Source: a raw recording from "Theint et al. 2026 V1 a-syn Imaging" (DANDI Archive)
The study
Thy1-jRGECO1a mice were injected in primary visual cortex (V1) with alpha-synuclein pre-formed fibrils, which seed aggregates like those of Lewy body dementias, or with a control solution, then imaged awake through a cranial window over the following months.

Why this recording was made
It is one of many, from several mice, of spontaneous activity (black screen) or responses to drifting gratings. Here an awake, head-fixed mouse faces a black screen 5 months after injection; the file does not say which injection it got. Upper layers of V1 are imaged. jRGECO1a is a red calcium indicator that brightens in neurons and their processes when they fire; it does not report aggregates. Left: fluorescence, fixed contrast. Right: same field, rise above each pixel's 30th percentile in this clip, 0% (black) to +80% (white); faint flickering grain is photon noise. Pixels are 1.1 µm. The clip is 59.6 s (150 frames, 0.4 s apart, each averaging 4 raw frames) from a 3000-frame recording, so very brief events are blurred. Frames were rigidly aligned and smoothed; motion in depth and bleaching are uncorrected. The picture may be rotated or mirrored. No stimulus is recorded; the clip was not chosen for its content and may be uneventful.

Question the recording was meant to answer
How does cortical alpha-synuclein pathology affect spontaneous neuronal activity in V1? For this clip: which structures brighten, when, and do they do so together or separately?

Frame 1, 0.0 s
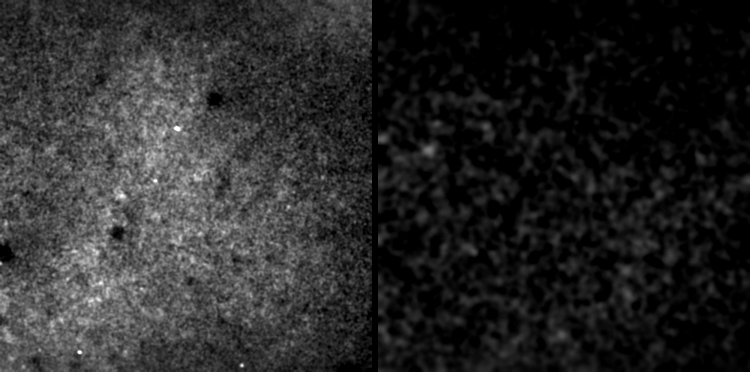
The tissue is the upper layers of mouse V1, where excitatory cell bodies sit among the axons, dendrites and synapses of the neuropil. When a Thy1-jRGECO1a neuron fires, voltage-gated channels admit calcium, which binds the indicator and brightens it. In V1 cells of such mice the signal halves in roughly 0.1 to 0.2 s after a visual response (PMC6181368), and in about 0.4 s with viral expression (PMC4846379), so it can fade within one or two frames unless firing continues. With a black screen, activity comes mainly from recurrent cortical circuits, long-range inputs and arousal state. Seeded alpha-synuclein can disturb presynaptic release and neuronal health, so the study asks whether spontaneous firing changes. This animal's injection is unknown, and nothing here identifies aggregates.

At the start the network looks quiet. Photon noise hides most cells in a single frame, but faint rings about 10 to 13 µm across dot the plane. They suit neuronal somata whose indicator is excluded from the nucleus, so the plane probably lies in layer 2/3. The round, sharply dark gaps are probably blood vessels crossing the plane, since blood carries no indicator. A few compact bright spots are probably indicator accumulated in lysosomes, which is known in these mice, or autofluorescent lipofuscin; steady brightness alone does not mean firing. Relative to baseline, only one small patch and a fainter short one stand slightly above the noise, possibly local calcium in a process or soma, with no coordinated neuropil rise.

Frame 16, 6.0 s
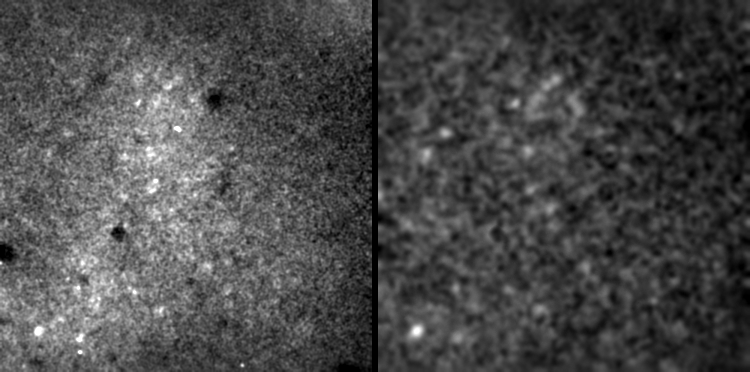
The network has left its quiet state and is active in brief, field-wide episodes. After a lull, neuropil brightens broadly at 3.2 to 4.0 s, by about 7 to 12%, is near baseline at 4.4 s and below it at 4.8 s, then climbs from 5.2 s to about 18% at 6.0 s. Such a shared rise probably reflects many axons and dendrites receiving common recurrent, long-range or arousal-linked drive; layer 2/3 neuropil in V1 is known to fluctuate coherently over at least 200 µm (PMC5519560). The quick fall is no objection, because jRGECO1a can lose most of a brief signal within one frame.

Within each episode, different compact structures stand out. Three light up strongly at 4.0 s, the two clearest are dimmer in the same places at 4.4 s, and all are gone by 4.8 s, as decaying transients would be. At 6.0 s another one near the edge brightens instead, with weaker short segments beside the upper vessel. Their size suits somata, recruited in changing subsets. The steady bright spots do not join in, consistent with indicator deposits or autofluorescence.

The faint, widespread signal at 0.0 s, gone by 0.8 s, may after all have been a weak neuropil rise.

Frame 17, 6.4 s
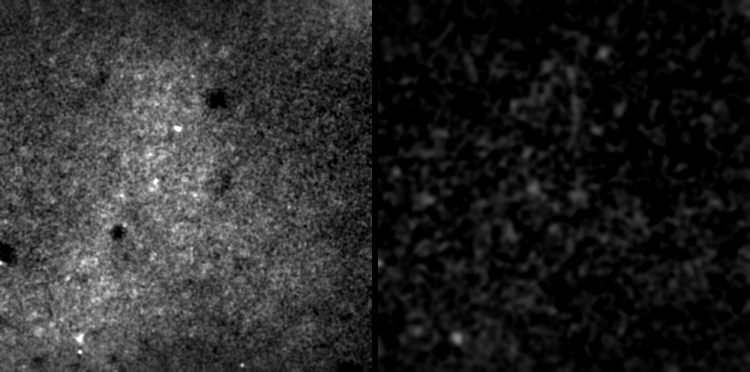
The shared episode ends as firing stops: within 0.4 s the neuropil falls from about 18% to 1% above baseline, and the compact structure that was brightest at 6.0 s drops to about a third of its rise, leaving a weak remnant in place. That is the pace expected of jRGECO1a in these mice, whose signal halves in roughly 0.1 to 0.2 s (PMC6181368). The steady bright deposits, only a few micrometres wide, keep their brightness, and the vessel gaps change no more than noise allows. A shift of the brain in depth is therefore not needed to explain the loss, though a very small one cannot be excluded.

This supports my 6.0 s reading of field-wide firing episodes and changing active subsets. One lower-left structure behaves differently. Lying just above a steady bright point, it has been raised by roughly 30 to 50% since 5.2 s and stays so at 6.4 s while the neuropil falls, so it is probably a soma or thick process firing on its own course. A faint thin segment beside the upper vessel remains, possibly a process or the vessel's edge.

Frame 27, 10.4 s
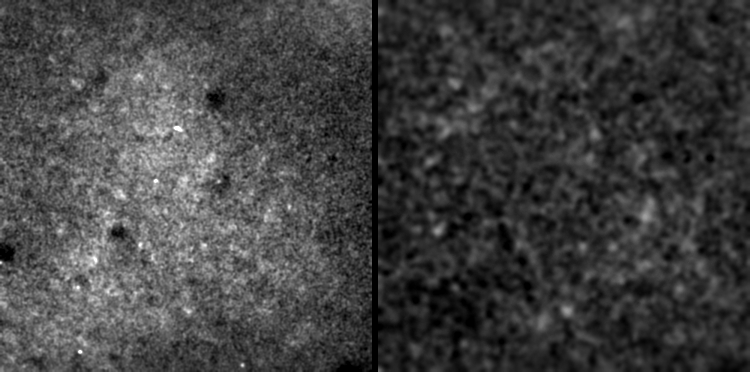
The neuropil keeps flickering between mild field-wide rises and baseline: up at 7.2 s, below baseline at 7.6 s, up at 8.4 and 8.8 s, lower at 9.2 s, back to baseline at 10.0 s and raised by about 14% at 10.4 s. Each drop is within the reach of jRGECO1a once firing stops, and the vessels and steady deposits stay put, so these are probably short bouts of shared synaptic drive.

A few cells follow their own courses. One on the left stays above baseline from 8.4 to 9.6 s and then fades. Another, below the right-hand vessels, is the interval's strongest: it jumps to about 90% at 8.8 s, fades to 60% at 9.2 s and 40% at 9.6 s, then brightens again to about 70% at 10.0 s, just when the neuropil is at baseline. This fading and re-brightening in one place fits two bursts of firing in a soma, the second outside any shared episode. The two structures bright at 7.2 s are gone by 7.6 s, which brief firing also allows.

The lower-left structure raised at 6.4 s stays up at 6.8 s, weakens at 7.2 s and has returned to baseline by 7.6 s, so it is not a fixed deposit.

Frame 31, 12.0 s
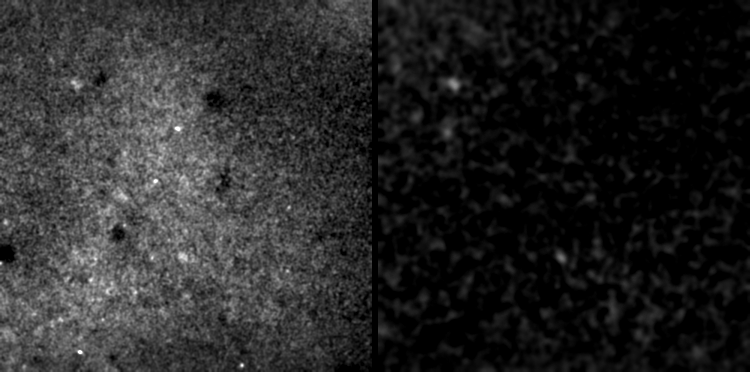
The network passes through one brief, shared episode. The neuropil's diffuse rise is about half as strong by 10.8 s and weaker still at 11.2 s. At 11.6 s it returns to about 14%, together with a cluster of about five compact structures and a faint, thin process. By 12.0 s nearly all of this is gone.

Neurons firing together could raise calcium this abruptly, and its loss within 0.4 s fits the quick decay of jRGECO1a after a short burst. The steady deposits do not dim along with it, so the imaged plane has probably not changed. One structure below the middle vessels, probably a soma, leaves a weaker remnant in the same place at 12.0 s, as a decaying calcium transient would.

Another cell, beside a small vessel on the left, is raised at 10.4 s, weaker at 10.8 and 11.2 s, then stands out at 11.6 s and stays just as bright at 12.0 s while the neuropil falls. It behaves separately, probably by continuing to fire after the shared bout has ended.

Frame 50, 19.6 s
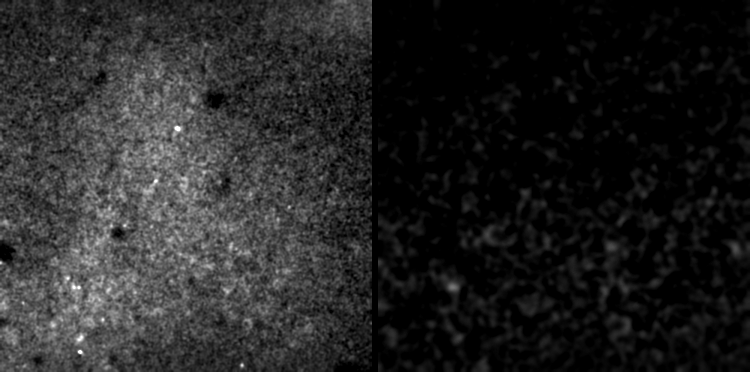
Activity over this interval centres on one longer shared bout, in which separate cells take turns. After a single very quiet frame at 12.8 s and another at 14.0 s, the neuropil holds a rise of about 9% from 14.8 to 15.6 s, then returns to baseline at 16.0 s and falls below it.

Three somata show different courses around it. The one beside the upper vessel leads, rising at 14.4 s with the neuropil still at baseline, and fades over 1.2 s. Its neighbour to the left peaks at 15.2 s. A third, between the two right-hand vessels, builds stepwise from 14.4 s, peaks at about 70% at 15.6 s, halves by 16.0 s and is nearly gone at 16.4 s. Such staggered rises and gradual losses in fixed places fit calcium transients in individual cells within a shared bout.

The neuropil is mildly raised at 17.2 s, below baseline at 17.6 s, raised at 18.0 and 18.4 s, and near baseline by 19.6 s. This is a quiet network with brief, weak shared drive. At 19.6 s one lower-left spot stands above baseline, perhaps a cell beginning to fire as the field stays quiet.

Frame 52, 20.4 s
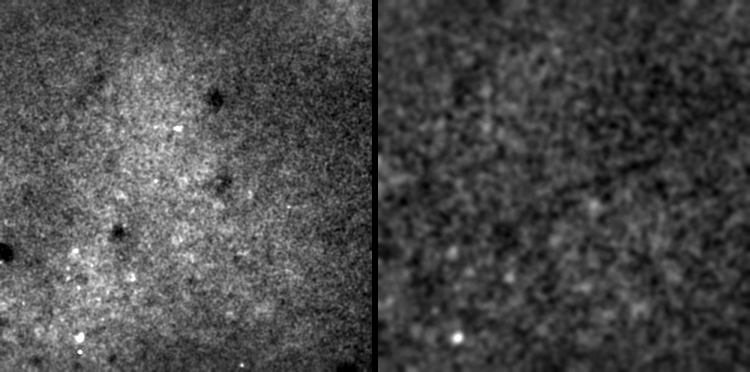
One compact structure at lower left brightens before the surrounding neuropil does. It begins to rise at 19.6 s, stands out strongly at 20.0 s, while most of the tissue is still near baseline, and stays bright at 20.4 s as the neuropil rises by about 17% across the whole field. This order suggests a local event separate from the shared rise, probably calcium entering a soma or thick process. A steady bright deposit about 14 µm below it keeps its brightness throughout, so refocusing is an unlikely cause.

The neuropil rise is probably common synaptic drive reaching many processes, since jRGECO1a can brighten this fast and the rise is nearly equal in every part of the field. One real change appears in the vessels: at 20.0 s a dark oblique streak extends from the upper-left gap, perhaps a capillary branch briefly in the plane. A small movement at that moment is possible, but the neuropil was still near baseline then, so the streak does not account for the rise. The faint spot from 19.6 s persists at 20.0 s and no longer clearly stands out at 20.4 s.

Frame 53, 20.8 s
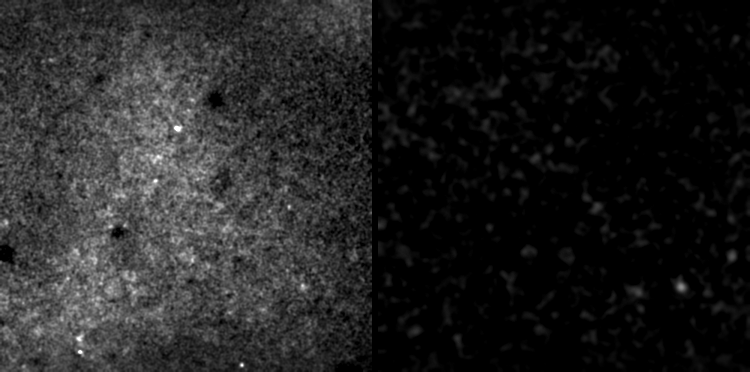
The shared neuropil rise collapses within 0.4 s, from about 17% to slightly below baseline. Calcium clearance can do this: jRGECO1a signals halve in roughly 0.1 to 0.2 s in V1 of these mice (PMC6181368). The steady deposits do not dim as the neuropil falls, so the same plane is probably still in view and shared synaptic drive remains the likelier cause of the 20.4 s rise.

The lower-left structure loses its signal more slowly than the neuropil: it peaked at 20.0 s, was slightly dimmer at 20.4 s, and a smaller remnant is left in place at 20.8 s. That stepwise fading supports a calcium event in a soma or process, ending on its own schedule.

As the neuropil falls, a compact structure at lower right brightens to about 40%, with a weaker neighbour beside it. It is probably a soma firing separately, outside the shared episode. Below and right of the middle vessel, a faint spot persists from 20.4 s but is much weaker, as a decaying transient would be.

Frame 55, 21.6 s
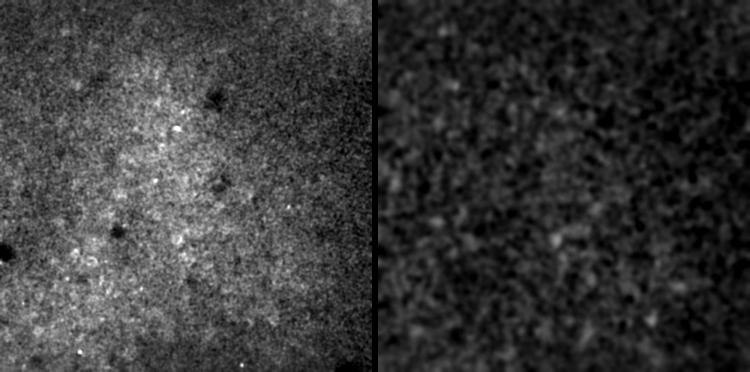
The neuropil is mildly raised again, by about 9% across the field at both 21.2 and 21.6 s. Two frames at this level probably reflect modest, sustained shared synaptic drive, because the steady deposits keep their brightness and the faint upper-left vessel gap varies no more than noise allows.

The lower-right structure fades relative to its surroundings, from bright at 20.8 s to a weaker remnant in the same place at 21.2 and 21.6 s. Part of that loss of contrast comes from the raised neuropil around it; its own signal declines only slowly, which suggests that a soma continues to fire while its calcium is being cleared.

The lower-left structure completes its decay, close to its baseline at both times. Other compact structures replace one another: one left of the right-hand vessels stands out only at 21.2 s, then another, between and below the vessels, builds from weak at 21.2 s to about 40% at 21.6 s. They are probably separate cells entering brief calcium events.

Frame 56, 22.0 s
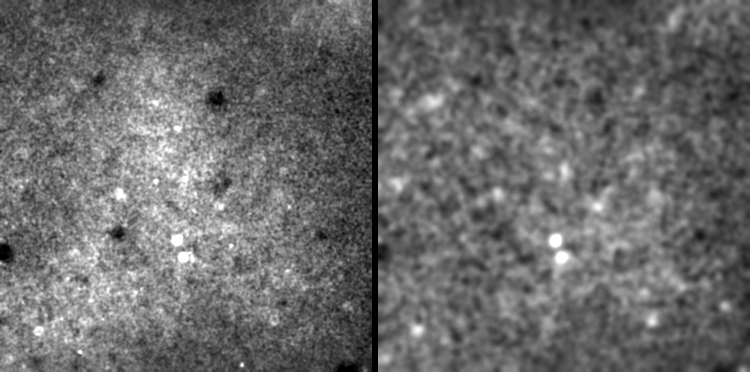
The neuropil brightens across the whole field within 0.4 s in the strongest shared episode so far, reaching about 33% above baseline and almost equally in every part of the field. Two neighbouring compact structures between and below the vessels rise far above it, to about 80%. The upper one is the structure that first stood out at 21.6 s, so it now builds over three frames from 21.2 s, and its partner, weaker until now, joins it. A stepwise rise in the same place fits calcium entering two somata, perhaps driven by the same input as the neuropil. Weaker spots beside the middle vessel and at lower left also stand out.

The vessel gaps and steady deposits stay essentially unchanged while all the tissue around them brightens. Real shared synaptic drive is therefore the likeliest cause. Depth drift would be expected to change the deposits or to affect parts of the field differently. Whether the pair fades together or separately will show how closely the two cells are coupled.

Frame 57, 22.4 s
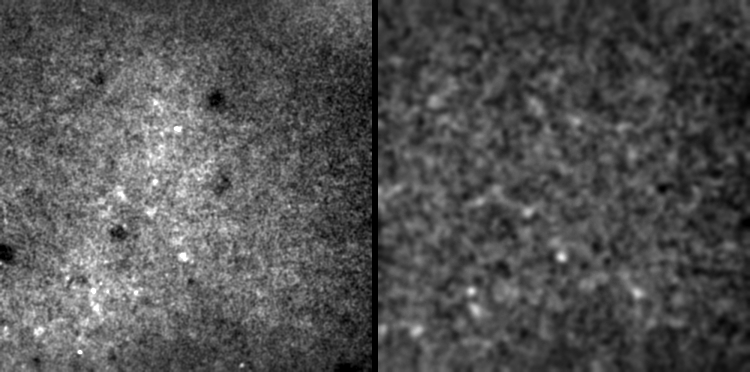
The shared episode starts to wane, but slowly: the neuropil is still about 22% above baseline at 22.4 s, two thirds of its peak. A single burst would have faded faster in these cells, so some firing probably continues.

The pair loses its signal unequally. The lower structure stays in place, dimming from about 83 to 68%, while the upper one, which appeared first at 21.2 to 21.6 s, falls from 81 to 47% and only just rises above the bright neuropil. An earlier onset followed by an earlier end fits two somata with their own spike trains inside a common bout.

The lower-left structure that joined at 22.0 s stays raised, and other spots stand out within that part of the tissue. Single spots beside the middle vessel and at lower right also stand above the neuropil; one frame each is too little to separate brief firing from noise. The steady deposits remain as bright as before, so the turnover need not come from a change of plane.

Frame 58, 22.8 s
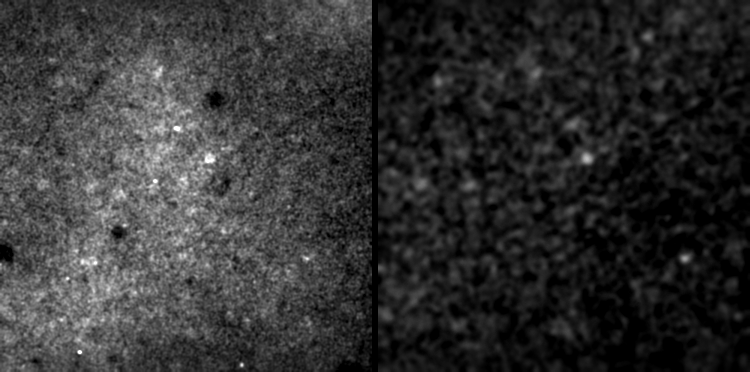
The shared neuropil signal subsides, from about 33% at 22.0 s through 22% at 22.4 s to 6% at 22.8 s. The decline takes two steps, about 0.8 s, slower than jRGECO1a clearance alone, so firing probably tapered off rather than stopping at once. Both members of the pair also fade in place, to about 20%, little above the neuropil, completing what look like real transients in two neighbouring somata.

The lower-left and lower-right spots from 22.4 s no longer stand out, and other weak points appear at left. Such single-frame turnover can come from brief firing or from noise. The steady deposits and main vessel gaps give no sign that the plane has moved.

As the neuropil falls, a compact structure between the two right-hand vessels brightens strongly, to about 60%, with another farther down to the right. The first lies where a soma was active around 15.6 s, so this is probably the same cell firing again, now while shared activity is waning.

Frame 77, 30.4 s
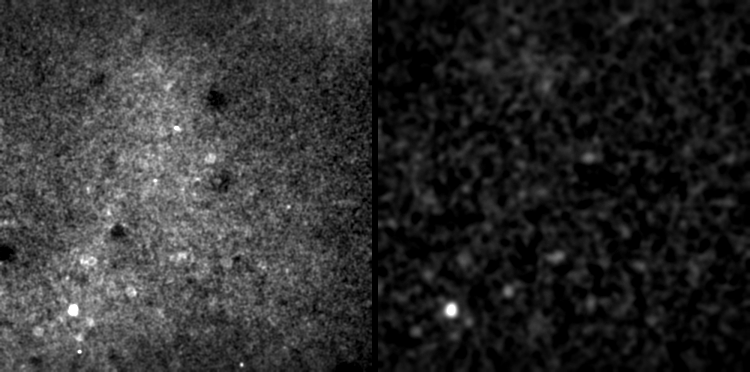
One compact structure at lower left is strongly active, probably a soma in which firing has admitted much calcium. It was faintly raised at 28.8 and 29.2 s, jumps to about 70% at 30.0 s and 80% at 30.4 s, while its neighbours weaken and the neuropil stays near baseline. That selectivity makes it a good example of a cell firing separately.

The interval's main shared episode came earlier. After a quiet spell around 24.0 s, when the neuropil sat slightly below its usual level, it rose mildly at 26.4 s and then to about 14% at 28.4 s, with several cells at once. A soma below the right-hand vessels, bright at 25.2 s and weakly raised from 26.4 s, built from 28.0 s to about 100% at 28.4 s, then faded through 94 and 63% to 22% at 29.6 s. That is a well-sampled calcium transient outlasting the neuropil. A structure against the middle-left vessel flashed with it at 28.4 s, and two lower-left neighbours joined and declined by 30.0 s.

The soma between the right-hand vessels is active at 26.4 s, silent at 27.6 s, and active again from 28.8 to 30.4 s. These cells seem to be recruited repeatedly, partly by shared drive and partly on their own.

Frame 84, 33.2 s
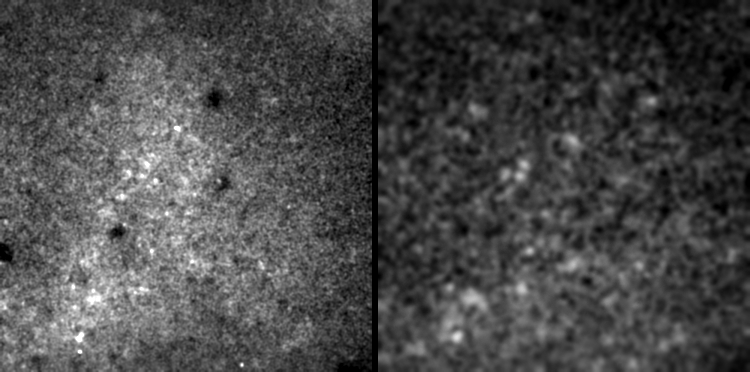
The strongly active lower-left cell quietens and then fires again. It fades in place from 80% at 30.4 s to about 50% at 30.8 s and 20% at 31.2 s, the course of a clearing calcium transient. At 31.6 s it jumps back to about 70%, together with the soma below the right-hand vessels and a 9% neuropil rise, and leaves a remnant at 32.0 s. That remnant is therefore the tail of a second transient. Its immediate neighbour, brighter at 30.8 s, follows a different course.

The neuropil drops to about 8% below its usual level at 32.0 s and stays there at 32.4 s. The baseline here is set by the dimmer third of the frames, so such a dip simply means an unusually quiet network. The neuropil then rises in two steps, at 32.8 s mainly in the lower right and at 33.2 s more widely, still stronger in the lower tissue, with a cluster of three compact structures left of the right-hand vessels and others at lower left. Shared synaptic drive spreading across the tissue could build this way, and the steady deposits show no change of plane.

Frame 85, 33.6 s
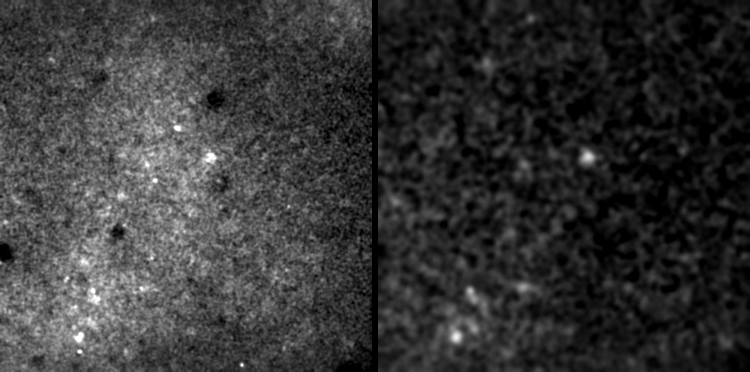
The shared neuropil rise weakens quickly but unevenly. It falls from about 17 to 8% above baseline within 0.4 s, most completely on the right, and stays highest at lower left. All but a faint remnant of the three-structure cluster goes with it. Calcium leaving jRGECO1a can clear this fast once firing stops, and uneven loss across the field suits regional differences in synaptic drive. The steady deposits do not change, so a shift of plane is not needed.

Against this fall, one compact structure between the two right-hand vessels brightens strongly, from 13 to about 60%, also in the raw fluorescence. It occupies the place of the soma seen at 15.6, 22.8, 26.4 and 29.2 s, so it is probably the same cell firing repeatedly. At 22.8 s it likewise rose as shared activity was fading, which hints that it is not simply following the neuropil.

At lower left, one structure stays raised by about 50%. It is the variable structure just above a constant deposit, so local firing is likelier than refocusing.

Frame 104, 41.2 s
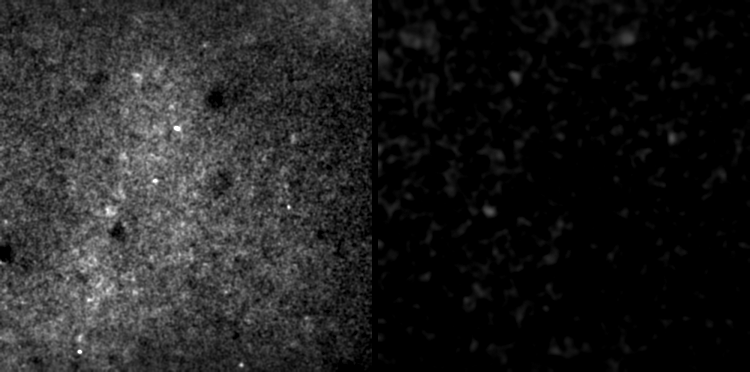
The network moves from patchy activity of individual cells into a long quiet spell. Many structures bright at 34.4 to 38.8 s are small rings, which confirms neuronal somata whose indicator is excluded from the nucleus. A strong burst comes first: at 34.4 s, with the neuropil about 14% up, several cells fire together, led by one at right that reaches about 110% and is gone by 35.2 s. As that shared rise collapses, the soma right of the upper vessels stays active for several seconds, well into the quiet spell.

The best-followed ring, below the right-hand vessels, is already raised at 34.8 s, climbs to about 100% at 36.4 to 36.8 s with the neuropil near baseline, remains near 80% at 37.6 s, drops to about 30% at 38.0 and 38.4 s just as the neuropil rises by 13 to 16%, recovers to about 60% at 38.8 s, then declines to baseline by 40.8 s. Firing independent of the shared drive, and renewed more than once, best explains this course. The lower-left structure is near baseline at 34.8 to 35.6 s and raised from 36.0 s while the deposit beneath it stays constant, so it too is probably active.

From 39.2 to 41.2 s the neuropil is mostly below its usual level, apart from a slight recovery at 40.8 s. Cells fade in place during this time, which looks like a genuine lull.

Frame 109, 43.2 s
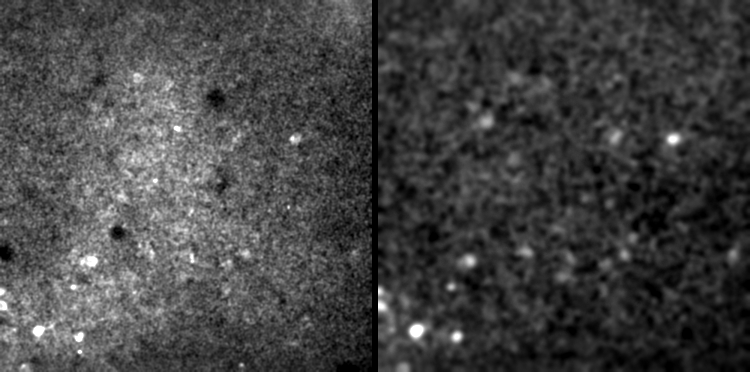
Cortical activity ends its lull, rising from near silence into a shared episode dominated by several neurons or processes at lower left. The network is even quieter at 41.6 s than at 41.2 s, with only weak single-frame spots through 42.4 s. Neuropil lifts slightly at 42.8 s, then brightens by about 14% across the whole field at 43.2 s.

Two lower-left neighbours give the clearest order: both emerge at 42.8 s, the right one ahead, and both are strong at 43.2 s, when a thin process appears beside the left one. Others join at the left edge, below the left-hand vessel and right of the upper vessels, the last in a place already faintly raised at 41.2 s and now about doubled in brightness. This stepwise recruitment fits calcium entering somata or dendrites, probably under common drive.

The main vessel gaps and the steady deposits change no more than noise from 42.8 s, so a depth shift is an unlikely cause. The lull, mostly below the usual level since 39.2 s, is the longest so far, and its abrupt end resembles a change of cortical state, though nothing here records arousal.

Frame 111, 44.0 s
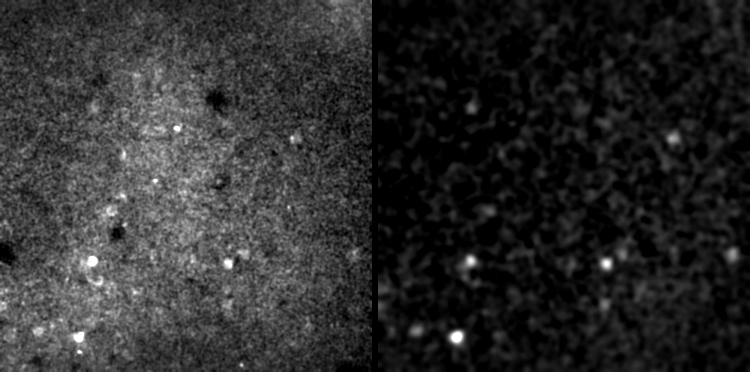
The shared episode breaks up into separate courses. At lower left, the left neighbour is still nearly as bright at 43.6 s as at 43.2 s, above 80%, and halves by 44.0 s; the structure right of the upper vessels follows the same course, from about 100 through 90 to 60%. Both probably kept firing for one more frame and then let calcium clear. This supports real firing at 43.2 s. The right lower-left neighbour does not fade at all but holds and edges up to its strongest so far at 44.0 s, probably through continued firing.

Other structures join late. At 43.6 s the one below the left-hand vessel is strong, another lights up at upper left, and a pair below the right-hand vessels brightens. By 44.0 s the pair's left member stays bright at about 80% while its partner fades, which suggests separate calcium events.

The neuropil is still raised by about 13% at 43.6 s, then drops to 3% in one step, a pace jRGECO1a allows once shared input stops. Cells outlasting it mark out local spike trains from common drive. Curved, probably somatic outlines appear and vanish as different cells brighten.

